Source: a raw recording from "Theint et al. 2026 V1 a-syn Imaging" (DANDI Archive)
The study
Lewy body dementias involve alpha-synuclein aggregates in cortical neurons and impaired visual perception. The authors inject primary visual cortex (V1) of Thy1-jRGECO1a mice with alpha-synuclein pre-formed fibrils, which seed aggregates, or a control solution, and image the awake mice through a cranial window over the following months.

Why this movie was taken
It is one of many recordings of spontaneous or visually evoked activity; nobody chose it for what it shows. It shows upper-layer V1, head-fixed, 1 month after injection; which injection is not stated. Two-photon imaging of jRGECO1a, a red calcium indicator that brightens when neurons and their processes fire; it does not report aggregates. Left: fluorescence, fixed contrast. Right: same field, dF/F above each pixel's 30th percentile, black 0% to white +100%; faint flickering grain is photon noise. By protocol, gratings in one of 8 directions were shown to the opposite eye for 1 s, with 3 s of gray between; onsets and directions are not in the file. The clip spans 0 to 59.6 s, 150 frames, each averaging 4 raw frames (10 Hz), about 0.4 s apart; 1.1 µm pixels. Frames are rigidly aligned and smoothed; motion in depth and bleaching are uncorrected.

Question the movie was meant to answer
How does cortical alpha-synuclein pathology affect neuronal activity in V1, here during visual stimulation?

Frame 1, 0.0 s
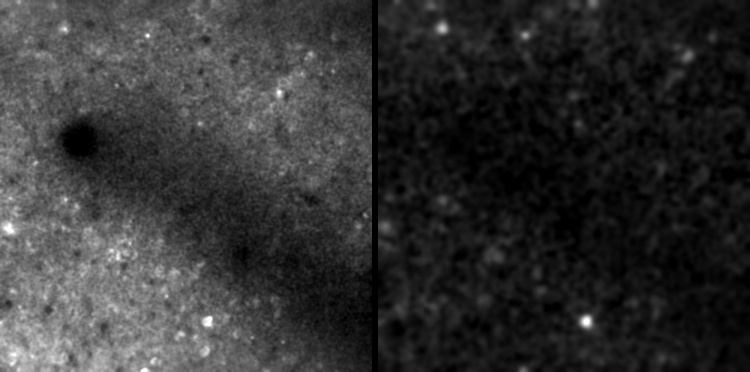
This is a patch of upper-layer visual cortex in an awake mouse, where excitatory neurons expressing jRGECO1a sit in a dense felt of dendrites and axons, the neuropil. When a neuron spikes, calcium enters through voltage-gated channels and the indicator brightens within tens of milliseconds, then fades quickly: half-decay averaged 110 to 180 ms in Thy1-jRGECO1a lines (PMC6181368), so a cell bright for a second is probably still spiking. Gratings reach these cells through retina and thalamus, and local excitation and inhibition help shape which directions each cell prefers, so in healthy V1 each grating recruits only a sparse subset. Seeded alpha-synuclein could disturb this by impairing presynaptic release or changing excitability, but the injection is not stated, so this clip alone cannot assign a cause.

At this moment few neurons fire. One compact, probably somatic source in the lower part of the field is strongly above its own baseline, a few weaker ones are active near the upper edge, and the neuropil is only mildly raised, about 7% above baseline. That fits a gray interval or a grating that drives few of these cells. Many cell bodies barely stand out from neuropil, as expected at low resting calcium. The dark disc with its diagonal shadow is probably a blood vessel diving into cortex and its overlying surface segment, which absorbs light; weak signal there does not mean silent neurons.

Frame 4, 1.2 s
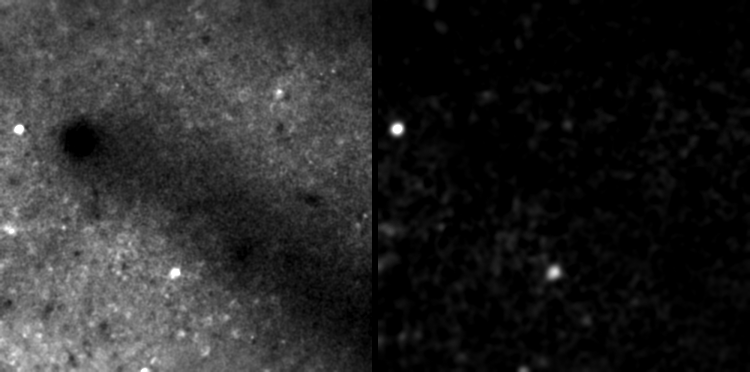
The set of active neurons turns over almost completely, within about 0.4 s. Until 0.8 s the lower cell dims gradually. Because jRGECO1a in these mice halves in about 150 ms, a decline this slow probably reflects spiking that tails off rather than clearance alone. At 0.4 s a cell near the upper edge brightens along with a faint thin process running from it, probably a dendrite invaded by back-propagating spikes, and then fades.

By 1.2 s those sources are nearly gone. Two other compact, probably somatic sources, one beside the vessel and one below its shadow, are strongly bright, while the neuropil falls abruptly from its mildly raised level to its floor. The fine pattern of the inactive tissue does not degrade across this step, so a shift in depth is an unlikely cause. One set of cells stopping as another starts, together with a fall in shared activity, is what a change of visual input would produce, such as a grating giving way to gray. Without onsets, an internal change of state remains possible.

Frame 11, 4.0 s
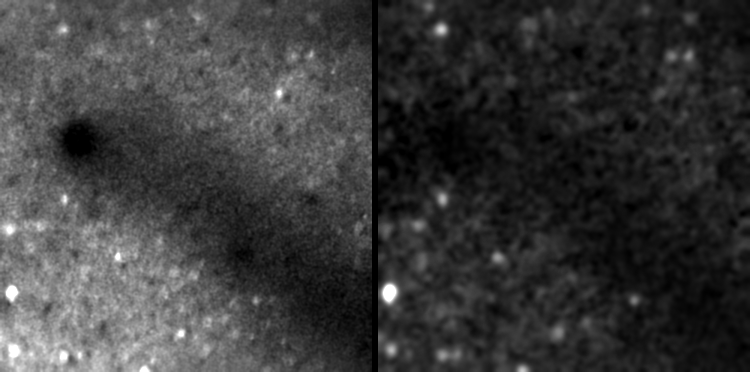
Activity passes from the two earlier cells to a larger, still sparse set, and shared activity then rises. The cell beside the vessel dims through 2.0 s and is gone by 2.4 s, while the one below the shadow fades more slowly and is lost by 3.2 s. Indicator left from a single burst should be nearly gone within one frame, so these declines over a second or more probably reflect spiking that dwindles at different rates in the two cells.

Other cells peak in turn: a neighbour of the second cell at 2.4 s, one on the lower flank of the shadow at 2.8 s, then one below the vessel at 3.6 s. A cell at the left edge climbs from 2.8 s and becomes the brightest by 4.0 s, probably through repeated spiking.

The neuropil brightens from 3.6 to 4.0 s, as if many axons and dendrites were being driven together. A grating or arousal could do this. The fine pattern of inactive tissue is clearly disturbed at about 2.0 s and again from 3.6 to 4.0 s, so the animal probably moved, which suits arousal and may distort some of these signals.

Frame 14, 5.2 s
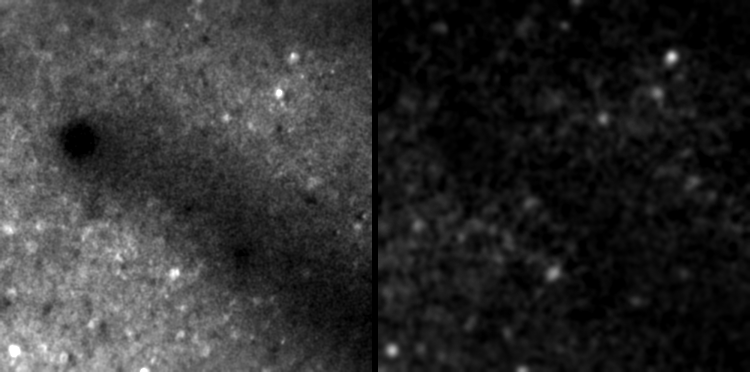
Shared activity peaks and subsides, while individual cells go on firing in a staggered sequence. The neuropil is highest at 4.4 s, is still raised at 4.8 s and has lost just over half its rise by 5.2 s. The swell lasts about 1.5 s at half height, roughly what a 1 s grating or a brief arousal change could produce; movement is evident in its first half.

The left-edge cell stays bright through 4.4 s, then fades stepwise and is almost lost by 5.2 s, as expected when spiking stops. A cell on the far side of the shadow is intense at 4.4 and 4.8 s and has dropped by more than half by 5.2 s. A lower-left cell peaks between, at 4.8 s. As they fade, the far-side cell's neighbour toward the upper edge peaks, and another cell below the shadow climbs from 4.8 to 5.2 s. These late risers brighten against falling neuropil and after the tissue pattern has largely steadied, so delayed input or different tuning is likelier than new entry into the focal plane.

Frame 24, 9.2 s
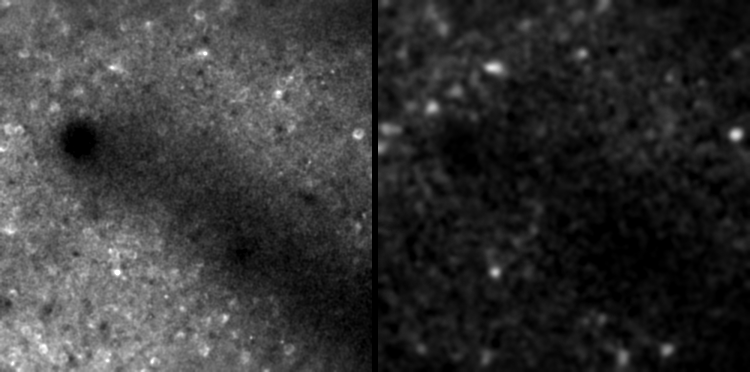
The network passes through sequential firing in single cells, then repeats part of an earlier pattern and enters a broader active state. From 5.6 s one cell in the lower left corner is bright against falling neuropil. The left-edge cell that dominated at 4.0 s fires again from 6.4 s and outlasts it, still bright at 7.2 s. Near the upper edge one cell climbs from 6.0 to 7.2 s, while another bursts at 7.2 s and has mostly faded by 8.0 s.

Between 8.0 and 8.8 s several cells that were active at 4.0 to 4.8 s come on again more weakly: one near the upper edge, the left-edge cell, one below the vessel and the one on the far side of the shadow. The repeat of the same cells 4 s later is a better sign of the grating cycle than the neuropil, which recovers only gradually.

By 9.2 s a different scattered set is active, some ring-shaped, as somata look when the nucleus holds little indicator. The elongated source above the vessel probably combines neighbouring cells; the tissue pattern is steady here, so movement need not be invoked.

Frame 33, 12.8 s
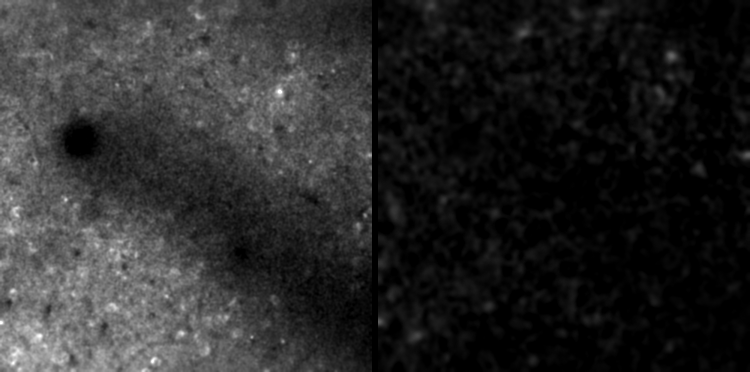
The active state breaks up into staggered firing, and the cells linked to the 4 s cycle then return as shared activity drops. As the neuropil dims between 10.0 and 10.4 s, the cells above the vessel have faded, yet a cell on the lower flank of the shadow peaks at 10.4 s and is gone by 11.2 s, which suits a short burst. In contrast, the right-edge cell stays bright from 9.2 to 11.2 s and is weakening by 11.6 s. With an indicator this fast, that means repeated spiking.

The neuropil rises briefly at 11.6 s with a partly different set of cells, then falls by about a tenth in one frame at 12.0 s. The fine tissue pattern is intact across the drop, so it looks like withdrawal of shared drive rather than movement in depth.

Out of that drop, the left-edge cell fires clearly at 12.4 s, with a cell near the upper edge; a cell toward the upper edge beyond the shadow follows through 12.8 s. They were also active near 4 s, and some near 8 s. Their return at 4 s spacing supports grating drive, even though most other cells fall quiet.

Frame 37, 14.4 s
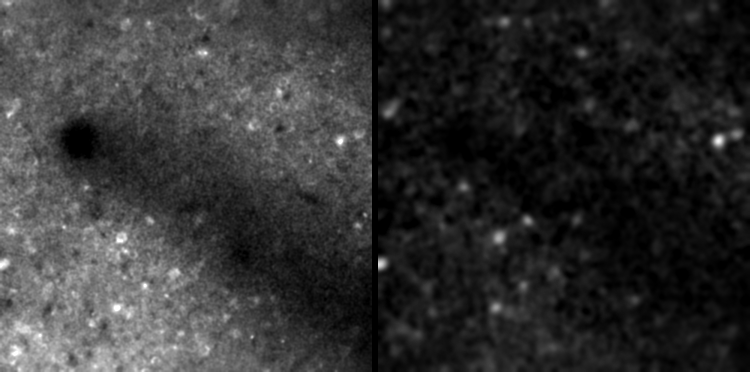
The network climbs out of its near-silence through staggered recruitment of individual cells rather than one synchronous volley, and many are cells that fired about 4 s earlier. A cell at the very left margin appears at 13.2 s and is brightest by 14.4 s, a rise that probably needs repeated spiking. A cell below the vessel and shadow also builds, from 13.6 to 14.4 s. A right-edge source flares at 13.6 s, another near the upper edge peaks at 14.0 s and is weaker by 14.4 s, while a bright source beyond the shadow emerges only then.

The left-margin and upper-edge cells, together with one above the shadow, were also active between 9.6 and 11.2 s. They therefore occupy the later part of the cycle, 1.2 s or more after the left-edge cell and its companions. This is what firing after a grating, in the gray interval, would look like, so the recruitment fits the 4 s rhythm.

The neuropil brightens slightly at 13.6 s, falls at 14.0 s although many cells are active, then partly recovers, so somatic firing does not track the shared signal closely. Two lower-left cells are bright essentially only at 14.0 s, as a very brief burst reported by a fast indicator would be.

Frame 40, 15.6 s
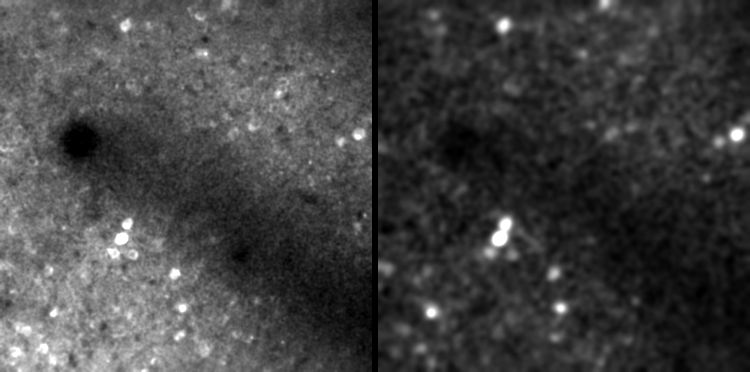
After another brief lull, a tight group of neurons below the vessel ignites together as shared activity rises. By 14.8 s many cells active at 14.4 s have dimmed and the neuropil dips. Beyond the shadow, activity switches to an adjacent cell, the right-edge cell of 9.2 to 11.2 s, which stays bright through 15.6 s, probably by repeated spiking.

At 15.6 s two touching cells jump from near baseline to among the brightest signals in the field, with two ring-shaped neighbours weaker beside them. The brighter cell was already moderately active at 14.4 s, so it is firing again. A faint thin process nearby is probably an active dendrite. Common input or local excitation could recruit such neighbours together. Slight movement may contribute, but the size of the jump favours strong bursts.

The neuropil reaches about 16% above baseline, its highest so far. This comes 4 s after the rise at 11.6 s, but each time the cells that best mark the cycle had come on some 3.6 s before. If they mark gratings, this surge falls late in the gray interval, and internal drive is as plausible as a visual response.

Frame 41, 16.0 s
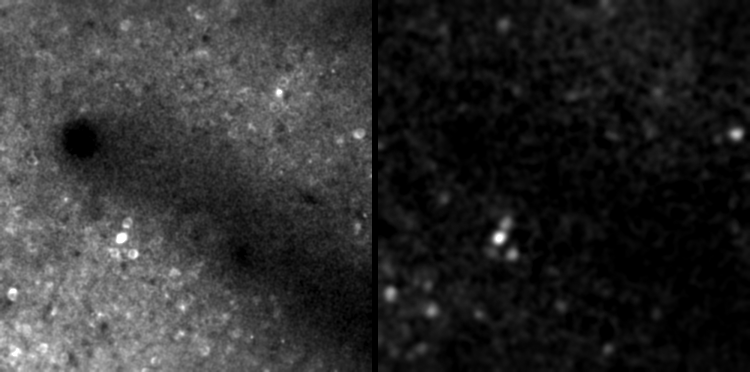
The shared rise ends abruptly, the tight group below the vessel comes apart cell by cell, and the cells that mark the 4 s cycle begin again. Within 0.4 s the field loses almost a fifth of its brightness, and the active cells near the upper edge and below the shadow are almost lost. In the group, the strongest cell stays bright while its touching partner and one ring-shaped neighbour fade, yet the other neighbour brightens. This unequal behaviour suggests that shared input recruited them but each spiked on its own schedule.

The loss is not too fast for calcium: at a half-decay near 150 ms, 0.4 s is enough to remove most of the signal. The tissue pattern is also intact, so withdrawal of shared drive is a better explanation than movement in depth.

As the neuropil falls, the left-edge cell fires and the bright-resting cell above the shadow rises well above its own baseline. Both were active near 4 and 8 s, and the left-edge cell at 12.4 s. A grating beginning about now would activate these few cells while damping the rest; in other mice most V1 neurons were suppressed by large stimuli (PMC3661981).

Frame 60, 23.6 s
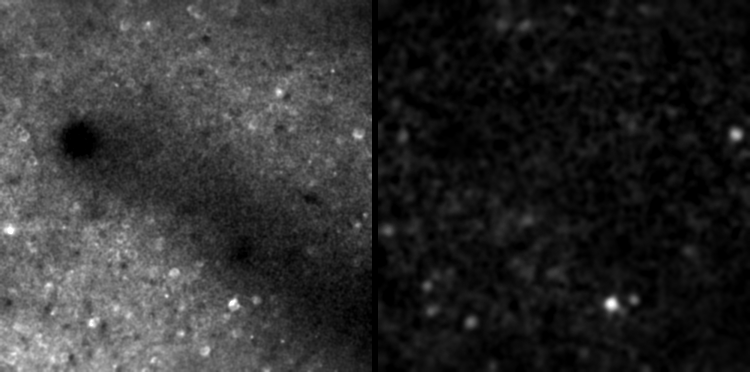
The network goes through a further round of activity, falls silent for a moment, then fires again with one cell of the touching pair leading. At 16.8 s the bright-resting cell above the shadow peaks. By 17.2 s the neuropil has risen and the tight group has mostly faded, while a different scattered set is active, including a left-edge source with faint thin processes, probably dendrites. Activity thins by 18.4 s, and at 20.0 s no cell is clearly above baseline.

That silence lasts only one frame. At 20.4 s the cells that mark the cycle return: one toward the upper edge beyond the shadow is intense, with the left-edge cell and one below the vessel weaker. They came on just after 4, 8, 12 and 16 s, so the timing supports grating drive, with the field-wide dip marking the switch.

The strongest cell of the tight group fires alone at 20.4 s and again at 22.0 s, when a process brightens beside it. Its touching partner joins strongly only at 22.4 s, so the two do not always fire as a unit. By 23.6 s both are lost, and a cell below the shadow dominates.

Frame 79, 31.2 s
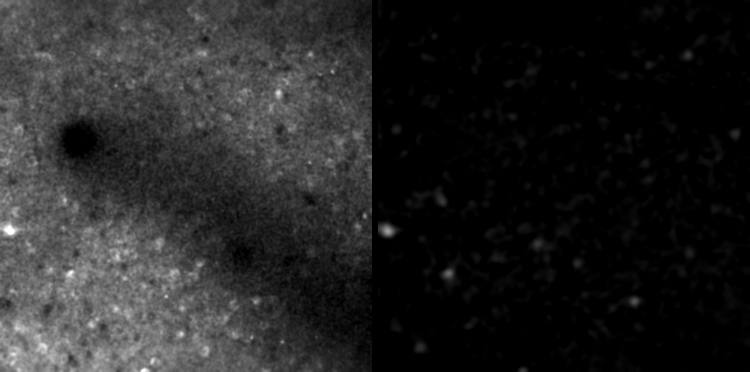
The network alternates between brief firing in the cells that mark the 4 s cycle and later, broader activity in other cells. As the cell below the shadow is lost, the left-edge cell, one below the vessel and a few others fire at 24.0 to 24.4 s, and the field is then almost silent at 25.2 to 25.6 s. The neuropil brightens at 26.0 s with a scattered set of lower-left neurons.

By 27.2 s the neuropil is at its floor, yet one cell below the shadow is intensely bright, suggesting a burst that does not depend on strong shared drive. At 28.0 to 28.8 s the bright-resting cell above the shadow fires strongly, with the left-edge cell. At 30.0 s a wider rise recruits mostly different cells from 26.0 s, and the cell below the shadow fires again. At 31.2 s that population is nearly silent; one lower-left cell is still fading, and a left-edge source with high resting signal is bright.

The rises at 26.0 and 30.0 s thus fall about 2 s after the early cells, as late activity in the gray interval would. They do not contradict a single 4 s cycle.

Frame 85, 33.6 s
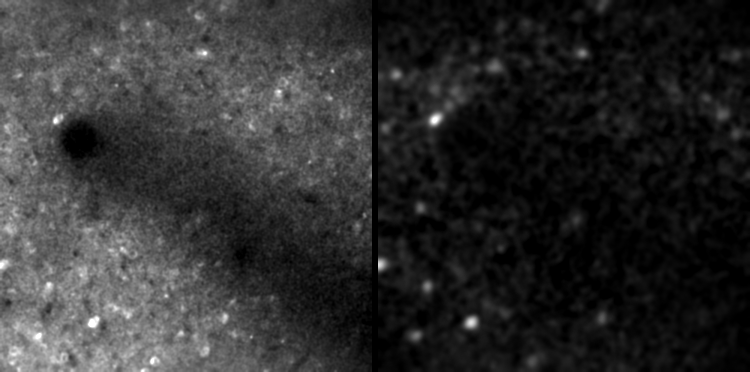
The network falls almost silent, then refills gradually, with different cells firing in turn. The left-edge source with high resting signal loses half its rise by 31.6 s and is nearly gone at 32.0 s. Almost every cell and the neuropil then sit near baseline.

From 32.4 to 32.8 s the neuropil brightens modestly and a small cluster above the shadow becomes active, including the bright-resting cell and its neighbour toward the upper edge, together with one below the vessel. These are the cells that have come on at each multiple of 4 s, so a grating probably began near 32 s, although the left-edge cell is quiet this time, as a cell not tuned to that direction would be.

A cell above the vessel is active at 32.8 s, and one below the shadow is clearest at 33.2 s but mostly lost by 33.6 s. At 33.6 s a compact source beside the vessel jumps to the strongest signal, probably with a burst, while several lower-left cells appear. The tissue pattern is steady, so these are new firing rather than structures brought into focus. They start about 1.6 s into the cycle, the stage at which the broader late activity has tended to begin.

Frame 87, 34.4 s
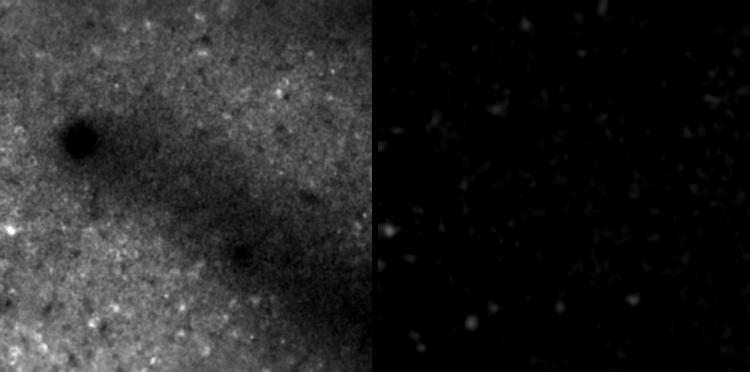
The modest shared rise ends in two steps: a few cells drop out first, then nearly the whole field darkens at once. By 34.0 s the source beside the vessel has lost most of its signal and several lower-left cells have weakened, while the strongest lower-left cell stays bright and the neuropil holds its level. This unequal fading suits a short burst in some cells and longer spiking in another. Between 34.0 and 34.4 s that cell falls to about a quarter of its signal and the neuropil drops to its floor.

Withdrawal of shared drive can explain the second step, because an indicator with a half-decay near 150 ms can lose this much in 0.4 s. The pattern of inactive tissue shows no clear disturbance, so movement in depth is not needed. A left-edge source quiet at 34.0 s is now bright in raw fluorescence and about a third above its own baseline. It has brightened this way several times before, so it is probably firing independently as the rest of the network falls quiet.

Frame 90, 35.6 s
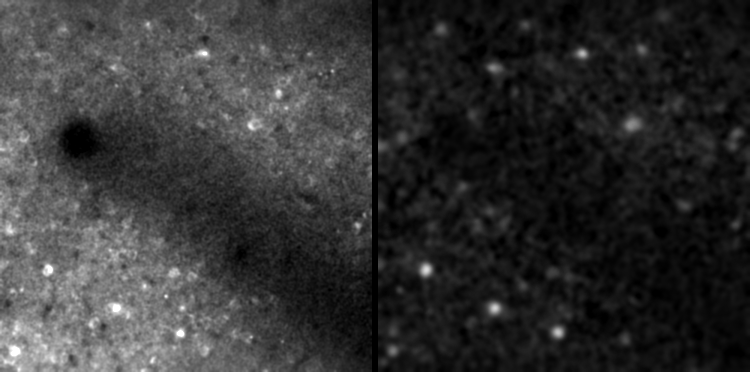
The network passes from isolated firing in near-silence into a new shared rise that recruits a different set of cells. At 34.8 s the neuropil is still at its floor, yet the fading lower-left cell rebounds and a ring-shaped cell below the shadow lights up, probably with bursts driven by local rather than field-wide input. Both lose most of their signal by 35.2 s. The ring stays faintly visible in raw fluorescence, so it is still in the focal plane and its spiking has probably stopped.

The neuropil then brightens from 35.2 to 35.6 s. Three spaced lower-left neurons strengthen across both frames, as repeated spiking would produce, alongside cells beyond the shadow and near the upper edge. Those last two have repeatedly fired in the later part of the 4 s cycle, so this rise fits gray-interval activity rather than a grating response. One member of the touching pair below the vessel is active at 35.2 s without its partner, as it was at 30.0 s, which shows that the pair can be driven separately. The tissue pattern is steady throughout, giving no reason to invoke movement.

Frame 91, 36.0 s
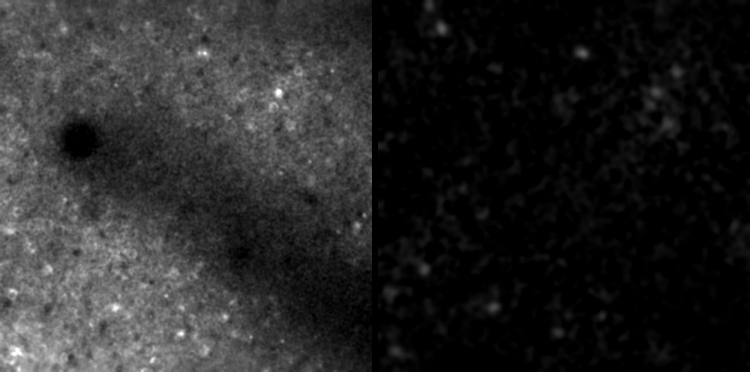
The shared rise collapses within 0.4 s, and the cells that mark the start of each 4 s cycle begin to fire. The neuropil returns to its floor and most recruited cells lose signal together, while the three lower-left neurons each drop to a weak remnant in the same place. Spiking that stopped in all three as shared drive withdrew explains this, since 0.4 s is more than two half-decays of jRGECO1a in these mice. The cell beyond the shadow disappears, whereas one near the upper edge keeps a moderate signal, so the withdrawal is not complete.

Against this fall, the bright-resting cell above the shadow rises about a quarter above its own baseline, joined by an upper-edge cell and, weakly, the left-edge cell. The tissue pattern is intact, so they are firing rather than returning to focus. Similar sharp drops came at 12.0, 16.0 and 20.0 s, each as these few cells came on. This is what a grating that excites a small subset and suppresses shared background activity would produce, though the mechanism of the suppression is not visible here.

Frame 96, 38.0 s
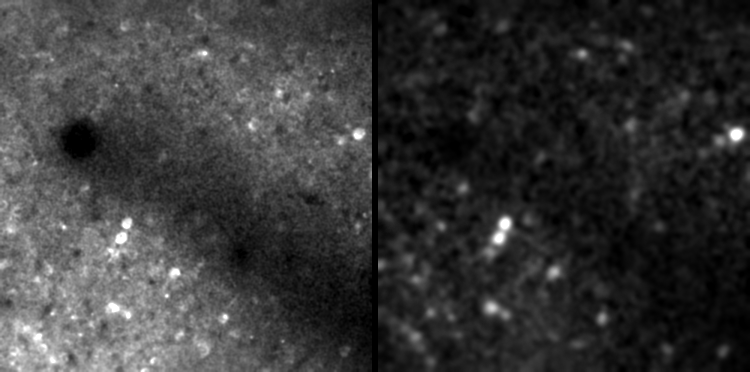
The network at large stays quiet for over a second while a few cycle-linked cells fire; a new shared rise then ignites the touching pair below the vessel. At 36.4 s the bright-resting cell above the shadow is at its peak, with one below the vessel and one toward the upper edge, and it is still active at 36.8 s. The neuropil reaches its floor by 36.8 s. The quiet is therefore a real lull in shared activity around a sparse response, at the stage of the cycle where a grating is probably on. The left-edge cell follows at 37.2 s.

At 37.6 s two neighbouring cells at the right edge, beyond the shadow, brighten. By 38.0 s one has weakened and the other is stronger, as a short burst beside continued spiking would produce. One member of the touching pair and a lower-left cell are already weakly active at 37.6 s. At 38.0 s both members of the pair are intense, a third neighbour is weaker, and the neuropil has risen.

This third joint firing, after those at 15.6 and 22.4 s, favours shared input or coupling, although each member has also fired without the other. The bright-resting cell fades simply because its own response has ended.

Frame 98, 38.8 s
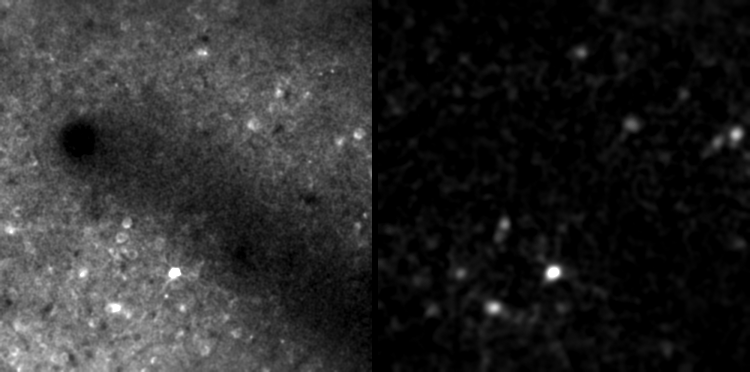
The shared activity holds for about another 0.4 s and then collapses, while one neuron below the shadow fires strongly against the falling background. At 38.4 s the touching pair stays intense and its third neighbour strengthens, as continued common drive would produce. By 38.8 s the neuropil is near its floor and the pair keeps only a weaker signal, yet both cells remain visible in raw fluorescence as thin rings. They have not left the focal plane, so an end to spiking with calcium clearance is the natural reading; the drop is no faster than jRGECO1a decay in these mice allows. The bright-resting cell shows no rise of its own, and the tissue pattern is steady, so a focal shift need not have exaggerated the pair.

The neuron below the shadow weakens at 38.4 s, then becomes the brightest cell, with faint thin processes, probably dendrites, extending from it. A fresh burst as shared drive withdraws fits. A lower-left cell stays bright throughout, suggesting more prolonged spiking. All this falls in the later part of the 4 s cycle, probably under gray.

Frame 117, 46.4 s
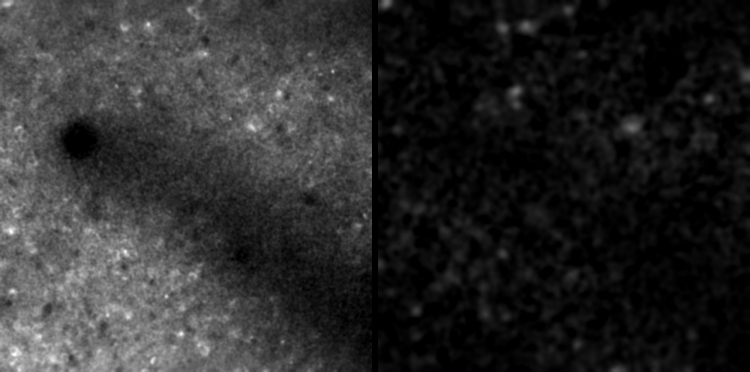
The network enters a subdued phase in which few neurons fire at a time, though cells tied to the 4 s cycle are not all silent. The cell below the shadow keeps firing through 39.6 s and leaves only a remnant at 40.0 s, when the other active cells are essentially lost. Few of the cells that mark the cycle respond between 40.0 and 40.8 s.

A cell bordering the vessel brightens at 41.2 s, and at 41.6 s a scattered burst follows that includes a cell above the vessel, one beside it and the cell below the shadow. Isolated firing continues at 42.4 s in a left-edge source and one beyond the shadow. Most of this has faded by 44.0 s.

At 44.4 s the left-edge cell fires clearly, and at 44.8 s the cell toward the upper edge beyond the shadow. By 45.2 s the neuropil brightens modestly with a few scattered cells, and after a near-silent dip it is slightly raised at 46.4 s. Gratings near 40 and 44 s would thus have driven only a few of these cells, through poor tuning match, adaptation or low arousal. The tissue pattern is steady, so loss of focus does not explain the quiet.

